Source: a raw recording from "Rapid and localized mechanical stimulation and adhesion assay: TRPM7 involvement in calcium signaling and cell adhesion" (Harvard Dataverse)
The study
The authors vibrate the soft gel beside human umbilical vein endothelial cells (HUVECs) with a glass probe and record intracellular calcium. One series varies the gel coating; another compares TRPM7 siRNA with non-targeting siRNA.

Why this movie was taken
It is one of many single-field recordings in the coating series, made to compare calcium signals between substrates. Here the 20 kPa polyacrylamide gel had no crosslinker or fibronectin, and no siRNA was used (from the file name); 37 °C. Left: DIC. Right: same field, YPet/ECFP ratio of the Cameleon FRET sensor (higher = more calcium), log colour scale: blue ≤1.5, cyan 2.0, green 2.7, yellow 3.7, red ≥5. Brightness follows sensor fluorescence; colour in dim areas is unreliable. 40x widefield, about 0.4 µm per pixel (inferred). The 17 frames are unevenly spaced: 0, 30, 60, 90, 120, 231, 236, 245, 255, 264, 275, 285, 315, 345, 375, 405, 435 s. The stimulus falls in the unfilmed gap between frames 5 and 6; per the paper, the probe was set 6 µm from the cell edge, vibrated at about 207 Hz and lifted. Its position is not logged. Fluorescence was smoothed and background-subtracted; no bleach or drift correction.

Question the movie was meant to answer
Does the calcium ratio in the cell differ before and after the vibration, and if so, where and when?

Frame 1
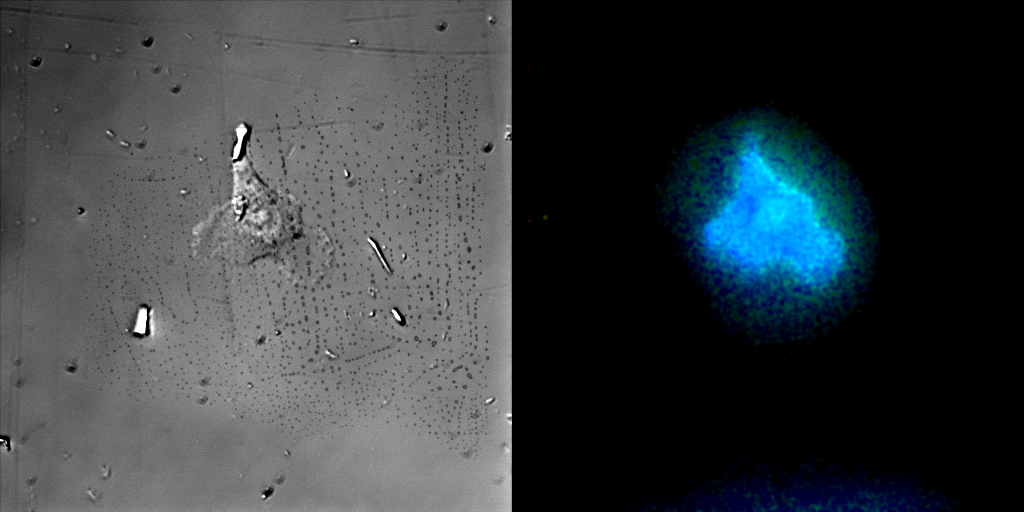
This is a single endothelial cell from the lining of an umbilical vein, resting with low cytosolic calcium. Such cells keep free calcium near 100 nM by pumping it out across the plasma membrane and into the endoplasmic reticulum. Force can open mechanosensitive channels (TRPM7 is the study's candidate). In earlier work with a similar probe on fibronectin-coated gels, the response needed extracellular calcium and spread through the cell by IP3-dependent store release (PMC3203865). The Cameleon sensor follows this: calcium-bound calmodulin folds onto its partner peptide, bringing ECFP close to YPet and raising the ratio.

The gel vibration will test whether force reaches those channels when the substrate carries no coupled fibronectin. Integrins normally grip fibronectin and link it to actin, so poor coupling might blunt the response. Yet the cell has clearly attached and spread, with broad, thin lamellar lobes on one side and a narrow tapered process on the other, so it has found some adhesion, perhaps through adsorbed serum protein or matrix it secreted itself.

The cell body sits at a ratio of about 1.8. The nucleus, recognisable in DIC, reads slightly higher (about 1.9), and a low patch beside it (about 1.7) overlies a refractile cluster, probably granules or a vacuole that disturbs the sensor signal. The flank beside the process reads about 1.94 while the margin between the lobes reads about 1.80. Such opposed edges can come from imperfect overlap of the two sensor channels, so they set the level of edge noise before any stimulus.

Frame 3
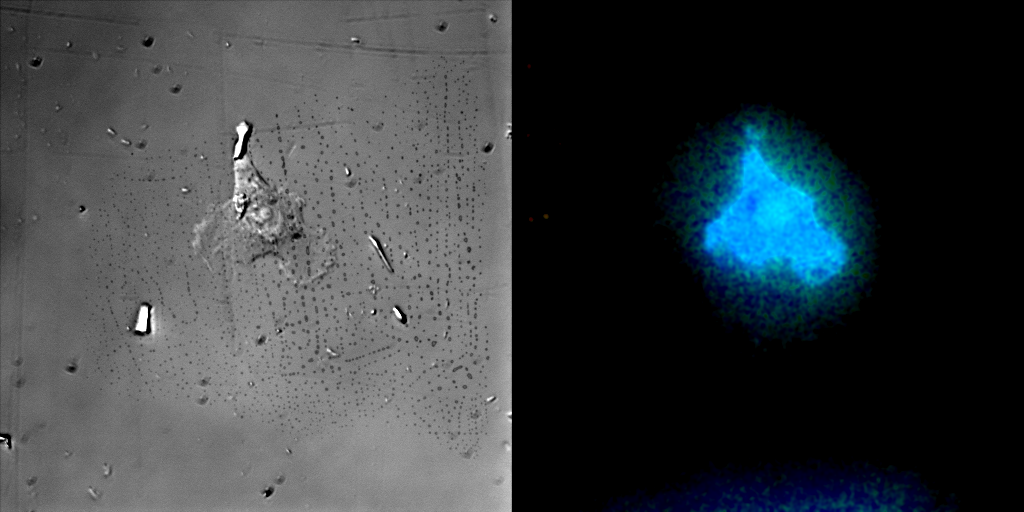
The unstimulated cell is holding its calcium near rest, which starts to answer whether the baseline is steady. Over these first three frames (0, 30 and 60 s on the recording's schedule) the body stays at about 1.83–1.86, with no spike, local flash or travelling wave, so leak into the cytosol and pumping out of it are probably close to balance. Oscillations briefer than the 30 s spacing could be missed.

The edges fluctuate more than the body, and in opposite directions. At 30 s the flank beside the process falls from about 1.94 to 1.81 while the margin between the lobes rises from 1.80 to 1.86; by 60 s the two have moved back toward each other. Calcium is unlikely to swap sides like this without changing the body between them, so varying overlap of the sensor channels is the likelier cause. The higher nuclear ratio and the low patch over the refractile cluster both persist, as fixed regional offsets would.

The margin between the lobes holds its place, while the lobe at the foot of the process's sloping flank loses sensor along its outer side, so that edge is probably thinning or withdrawing. The cell's attachment appears to hold without coupled fibronectin.

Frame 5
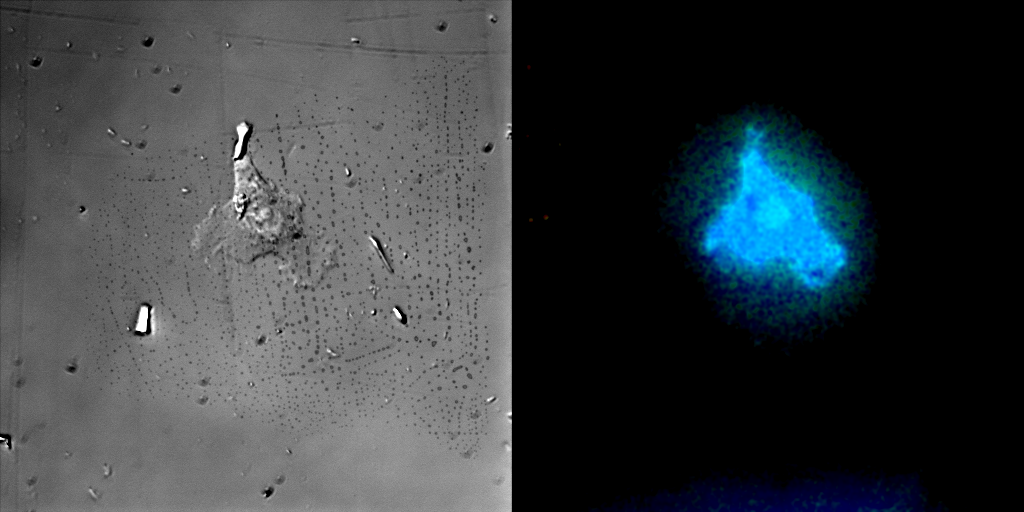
The cell ends its unstimulated period still at rest: through the last frame before the vibration (120 s on the recording's schedule) the body stays at about 1.84–1.85, with no spike or wave. Five samples over two minutes give a usable baseline, and suggest that settling onto an uncoupled gel has not left the cell with sustained high calcium. The slightly higher nuclear ratio and the low patch beside it persist, so any response should be judged region by region against these values.

The lobes are remodelling slowly on their own. The lobe at the foot of the process's sloping flank keeps losing sensor along its outer side while its tip grows brighter, so cytoplasm is probably shifting toward the tip as the side thins or withdraws. Small low-ratio spots near that tip lie where the layer is thin, and are weak evidence of a local calcium fall.

The main edge between the lobes is nearly stationary, moving by about half a micrometre or less, although its faint outer fringe near the other lobe draws in by up to about 1.5 µm. This gives only a slow pre-stimulus drift against which any later retraction can be judged.

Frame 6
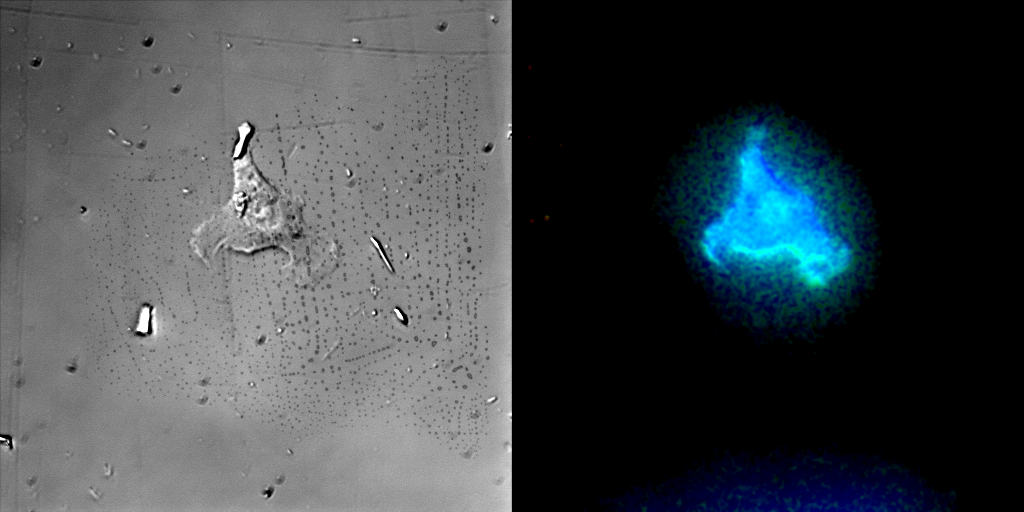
The cell comes out of the unfilmed vibration gap without a large calcium rise. In this first post-stimulus frame (231 s on the recording's schedule), the body reads about 1.87 and the nucleus 1.94, at most a few per cent above baseline. The margin between the lobes reads about 1.95, and the lobe at the foot of the process's sloping flank averages 1.92 (1.82–1.86 before), with spots near 2.2. Modest entry through mechanosensitive channels in these thin regions could do this. However, the flank beside the process falls to about 1.77, and paired high and low edges also arise when the two sensor channels are misaligned, as smaller versions before the stimulus suggest. A simple misalignment does not account for all of the rise in the lobe, so a small local response remains possible. A brief spike may also have ended unseen.

The shape change is clearer. The margin between the lobes has drawn back by about 1–4 µm, most toward the lobe on the refractile cluster's side, and become a sharp, raised arc; that lobe has narrowed into ridged folds. The thin lamella has probably been pulled in by actomyosin tension, its edge thickening between remaining attachments. The main edge had moved about half a micrometre or less in the preceding minute, so the retraction sped up or began during the gap. The vibration may have triggered it, but the timing alone cannot show that.

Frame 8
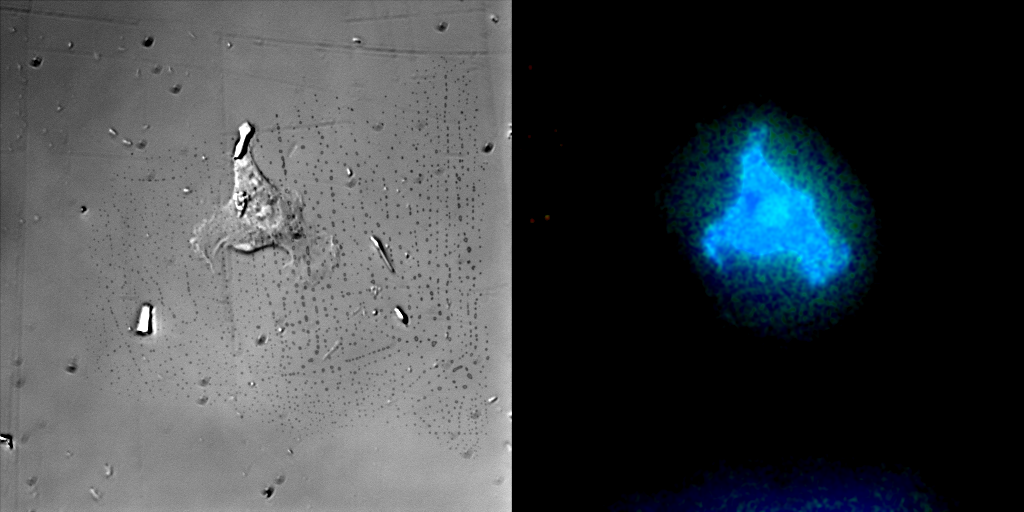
The cell is back at resting calcium within seconds of the first post-stimulus frame. The elevated ratio along the concave margin and lobe is already gone at 236 s on the recording's schedule and has not returned at 245 s. A small local calcium load could be pumped out or diffuse away in 5 s, but the low flank beside the process evened out at the same time. That pairing weakens the case for entry through mechanosensitive channels and favours misaligned sensor channels, perhaps because a moving edge or settling gel was caught between exposures. The body reads about 1.83, and the higher nucleus and the low patch beside it remain, as before vibration. No wave or store-release spike appears, though one could have ended in the gap.

The lamella is still drawing in while calcium is at rest. The margin moves inward by up to a further half micrometre or so, the shoulder of the lobe at the foot of the sloping flank loses sensor signal as it thins, and the raised rim of the arc begins to gather into a swelling near the other lobe. Cytoplasm pulled back from the edge is probably piling up there. The cell stays attached by its lobes and process.

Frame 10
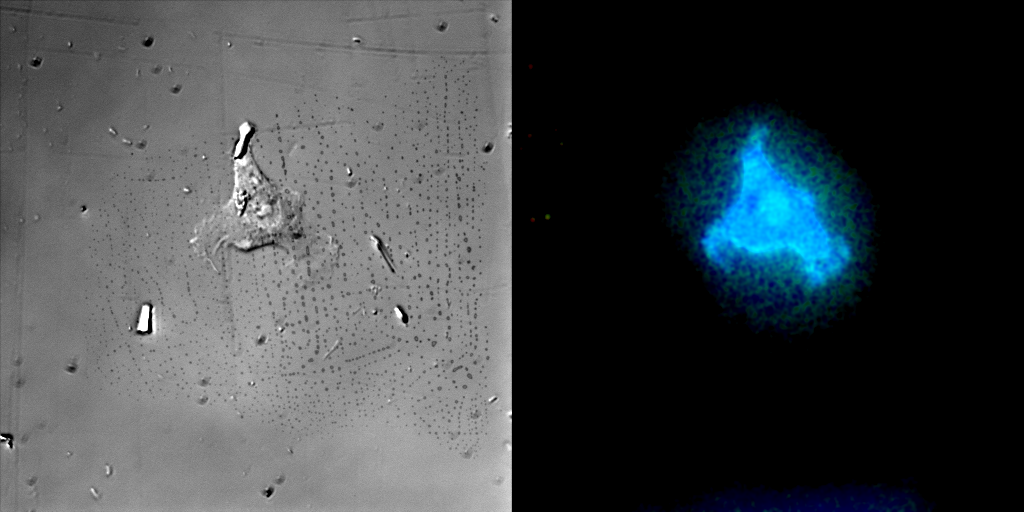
The cell stays close to resting calcium, now about half a minute after the first post-vibration frame (245 to 264 s on the recording's schedule). The body reads about 1.82–1.85, with no wave spreading from edge to centre, so there is no sign of delayed IP3-receptor release.

The ratio along the concave margin rises gradually from about 1.82 to 1.88 over these frames, while the flank beside the process falls from about 1.86 to 1.81. These are the same opposed edges as at 231 s, only smaller and within the range seen before vibration, so they are weak evidence of calcium entry at a tense edge.

The margin keeps retracting slowly, by another half micrometre or so. The bright relief that had run along the arc collects into a rounded swelling near the lobe on the refractile cluster's side, while the rest of the edge becomes a straighter, sharp border. Cytoplasm withdrawn from the lamella has probably gathered in that swelling under continuing tension. The lobes thin slightly, and the cell's attachments hold.

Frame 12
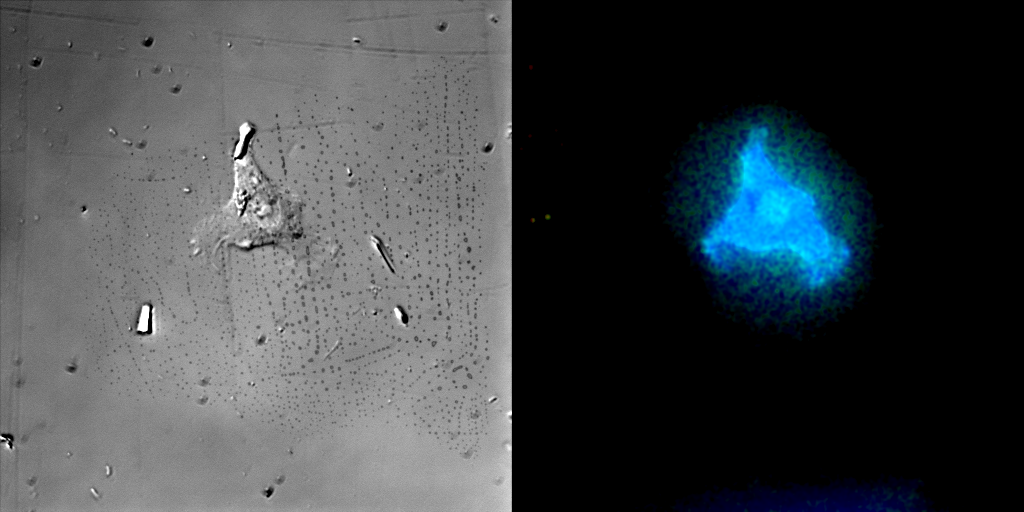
The cell remains at resting calcium, now nearly a minute after the first post-vibration frame (264 to 285 s on the recording's schedule). Its body reads about 1.83–1.85, within the pre-stimulus range, and no wave or flash spreads from any edge. Pumping still matches leak, and there is no sign of a late release from the reticulum.

The raised rim along the concave margin has mostly faded by 275 s, while the opposite flank beside the process reads higher; by 285 s a thin rim is back and the flank has fallen again. This see-saw is edge flicker, probably from small shifts between the sensor channels, rather than sustained calcium entry at a tense edge. The nucleus and the low patch beside it keep their offsets.

The retraction is nearly spent: the margin moves inward by only another few tenths of a micrometre, and the rounded swelling on it persists. The lobe on the refractile cluster's side loses sensor signal, and the fine fibre along its outer edge, probably a retraction fibre or fold left as the lamella withdrew, shortens and fades. That lobe is probably thinning, though slight defocus could add to the fading. The process and the opposite lobe hold their positions.

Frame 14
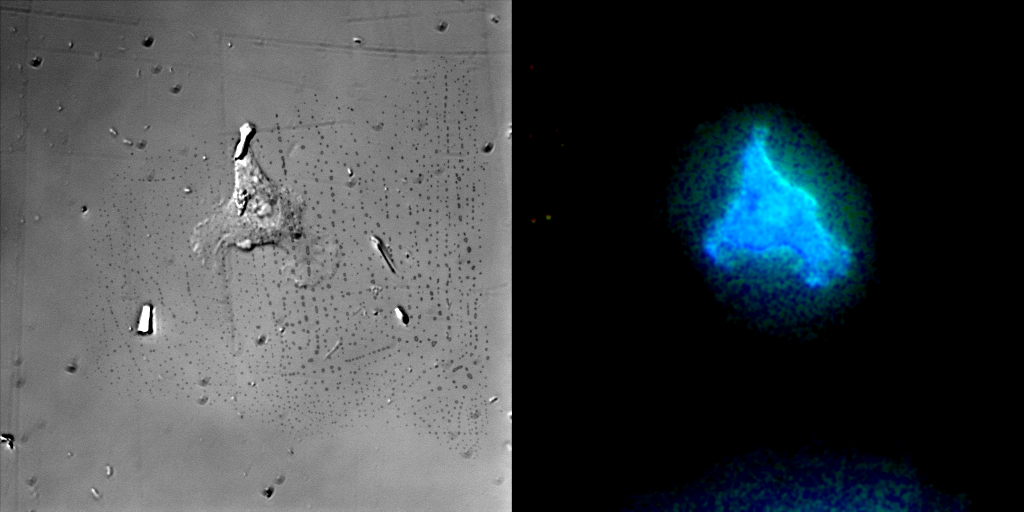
The cell still holds resting calcium, now nearly two minutes after the first post-vibration frame (285 to 345 s on the recording's schedule). Its body stays near 1.83, with no wave or flash, so neither channel entry nor store release appears to have been set off late, though the 30 s spacing could again hide brief events.

By 345 s the flank beside the process carries a high rim of about 1.97, while the concave margin has turned low, the reverse of the pairing at 231 s. Calcium is unlikely to build such opposed borders without spreading inward. This strengthens the case that much of the 231 s edge signal came from misaligned sensor channels rather than mechanosensitive entry.

The margin between the lobes has stopped retracting. It stays within about a quarter of a micrometre of its position at 285 s, with the rounded swelling still standing on it, so the withdrawn cytoplasm is neither released back nor spread out. The lobe on the refractile cluster's side, in contrast, regains some sensor along its inner edge by 315 s and its fine outer fibre is gone, so it is probably re-spreading by a few micrometres there. The process and both lobes stay attached.

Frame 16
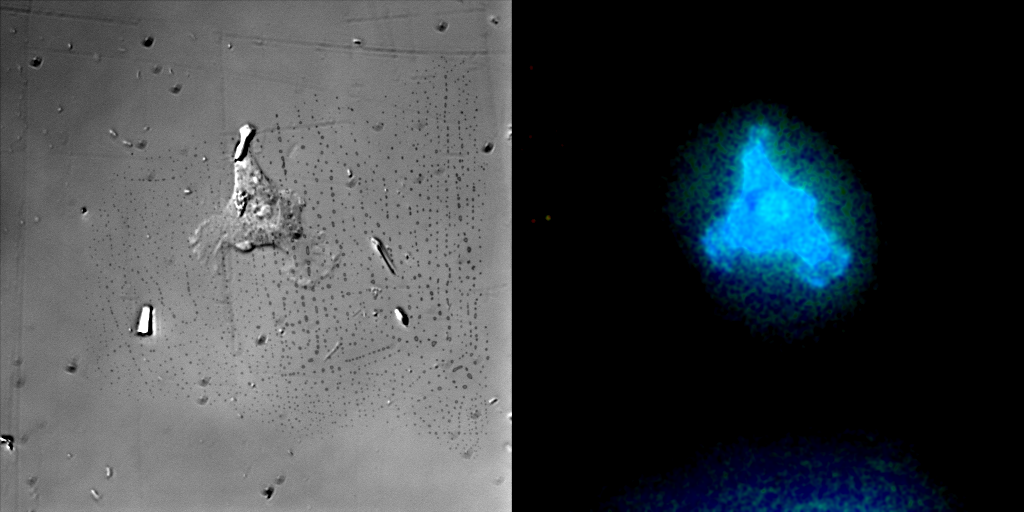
The cell stays at resting calcium nearly three minutes after the first post-vibration frame (345 to 405 s on the recording's schedule). Its body reads about 1.82–1.84, and no wave or flash travels through it, so pumping still appears to balance leak. Events shorter than 30 s remain hidden.

The high rim beside the process and the low concave margin weaken slightly by 375 s and are nearly gone by 405 s. That joint disappearance again fits sensor-channel misalignment better than two independent calcium changes. The low spots at the lobe tips also even out, so they were probably not lasting local calcium differences.

The nucleus still reads about 1.91, the same as before within a per cent or so, so its offset is a standing feature and not a late response. The margin between the lobes holds its retracted position with the rounded swelling in place, a stable new shape at resting calcium. The lobe on the refractile cluster's side looks more fan-shaped with several fine ridges, through slight re-spreading or refocusing, and both lobes and the process stay attached.

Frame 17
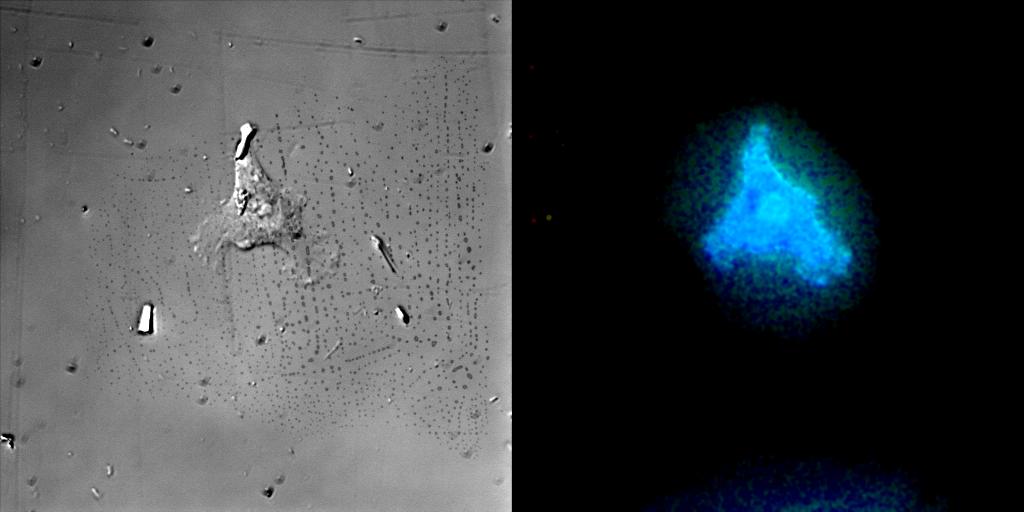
The cell ends the recording at resting calcium, more than three minutes after the first post-vibration frame. Its body still reads about 1.8–1.9 and the centre remains slightly higher, with no wave or flash. The thin high rim beside the process returns together with low patches along the concave margin and one lobe tip. This repeats the opposed pairing seen at 345 s, and again suggests misaligned sensor channels rather than local calcium entry.

The lobe outlines soften in both DIC and sensor fluorescence, so defocus is likelier than retraction; the crisper edges at 405 s were therefore probably refocusing too. The lobes and process keep their positions, so attachment persists.

Overall, the cell shows no sustained calcium difference before and after vibration. Weak force coupling without crosslinked fibronectin could explain that, but this one cell cannot test it, and a transient that ended between 120 and 231 s would have been missed.

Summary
An endothelial cell keeps cytosolic calcium low by pumping it outward and into the endoplasmic reticulum. Force-opened channels such as TRPM7 can raise it, and IP3-receptor release can amplify the rise. This movie shows the cell's calcium level through the Cameleon ratio, but not which channels are active.

The cell body rested at a ratio of about 1.83–1.86 from 0 to 120 s, with no spike or wave. After the unfilmed vibration it read about 1.87 at 231 s and 1.82–1.85 from 236 to 435 s. Edge signals at 231, 345 and 435 s came with opposite changes on the facing edge. The same pairing was present at 0 s and flipped by 30 s, before any stimulus, so misaligned sensor channels explain most of it better than calcium entry.

The cell's shape changed more than its calcium. Between 120 and 231 s the margin between the lobes drew back by about 1–4 µm and became a sharp arc, probably under actomyosin tension. It retracted another 1–2 µm or so over the next minute, then stopped. Its thickened rim gathered into a rounded swelling that lasted to the end. The lobes and tapered process stayed attached.

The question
No sustained difference is visible: the cell-body ratio after vibration stays within about 1 per cent of its earlier range from 236 s on, and the nucleus and lobes change little too. At 231 s the concave margin reached about 1.95 and one lobe 1.92, with spots near 2.2, but the opposite flank was low and both had evened out by 236 s. Misalignment does not account for the whole lobe signal, so a small, brief local response remains possible but weakly supported.

The movie answers the question partly. It argues against a lasting rise. Two fully coated cells from the same dataset rose strongly (from about 2.2 to nearly 5, and from about 2.1 to 3.0) and stayed raised for roughly half a minute to several minutes after filming resumed. A response that long-lived would have been caught here; a shorter one would not. In earlier work with a similar device on fibronectin-coated gels, 80% of control cells responded globally and 20% locally (PMC3203865). Two other uncoated recordings also lacked a large rise, but a few cells cannot show that absent fibronectin coupling was the cause, and neither the probe position nor delivery of force is recorded.

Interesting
The margin between the lobes retracted by about 1–4 µm across the gap and kept moving for about a minute, at resting calcium throughout the filmed part. Its main edge had moved only about half a micrometre in most places over the two minutes before, so the movement sped up or began in the gap. Vibration may have triggered contraction or detachment. Confidence is high for retraction, low for its cause. Continuous imaging of labelled actin and adhesions, with sham controls and a ROCK inhibitor, could test this.

A bright refractile body sits on the end of the tapered process, and sensor-filled cytoplasm runs along it. After the gap the body lay about 0.4 µm farther from the cell centre relative to gel debris, and most of that shift was lost over the next two minutes. The gel may have recoiled as the cell's pull eased and then been drawn in again, or may have relaxed slowly after the probe. Confidence is moderate for the shift, low for its cause. Traction microscopy with embedded beads could separate these.

The nucleus reads slightly higher (about 1.91–1.94) throughout, and the low patch beside it overlies a refractile cluster. Nuclear and cytosolic calcium were found to follow each other closely in HeLa cells (PMC8467696), so a fixed offset is more likely optical or due to sensor behaviour than a calcium difference. Confidence in the location is moderate to high, in a calcium difference low. A nuclear dye, a calcium-insensitive control sensor and ionomycin/EGTA calibration could separate these.

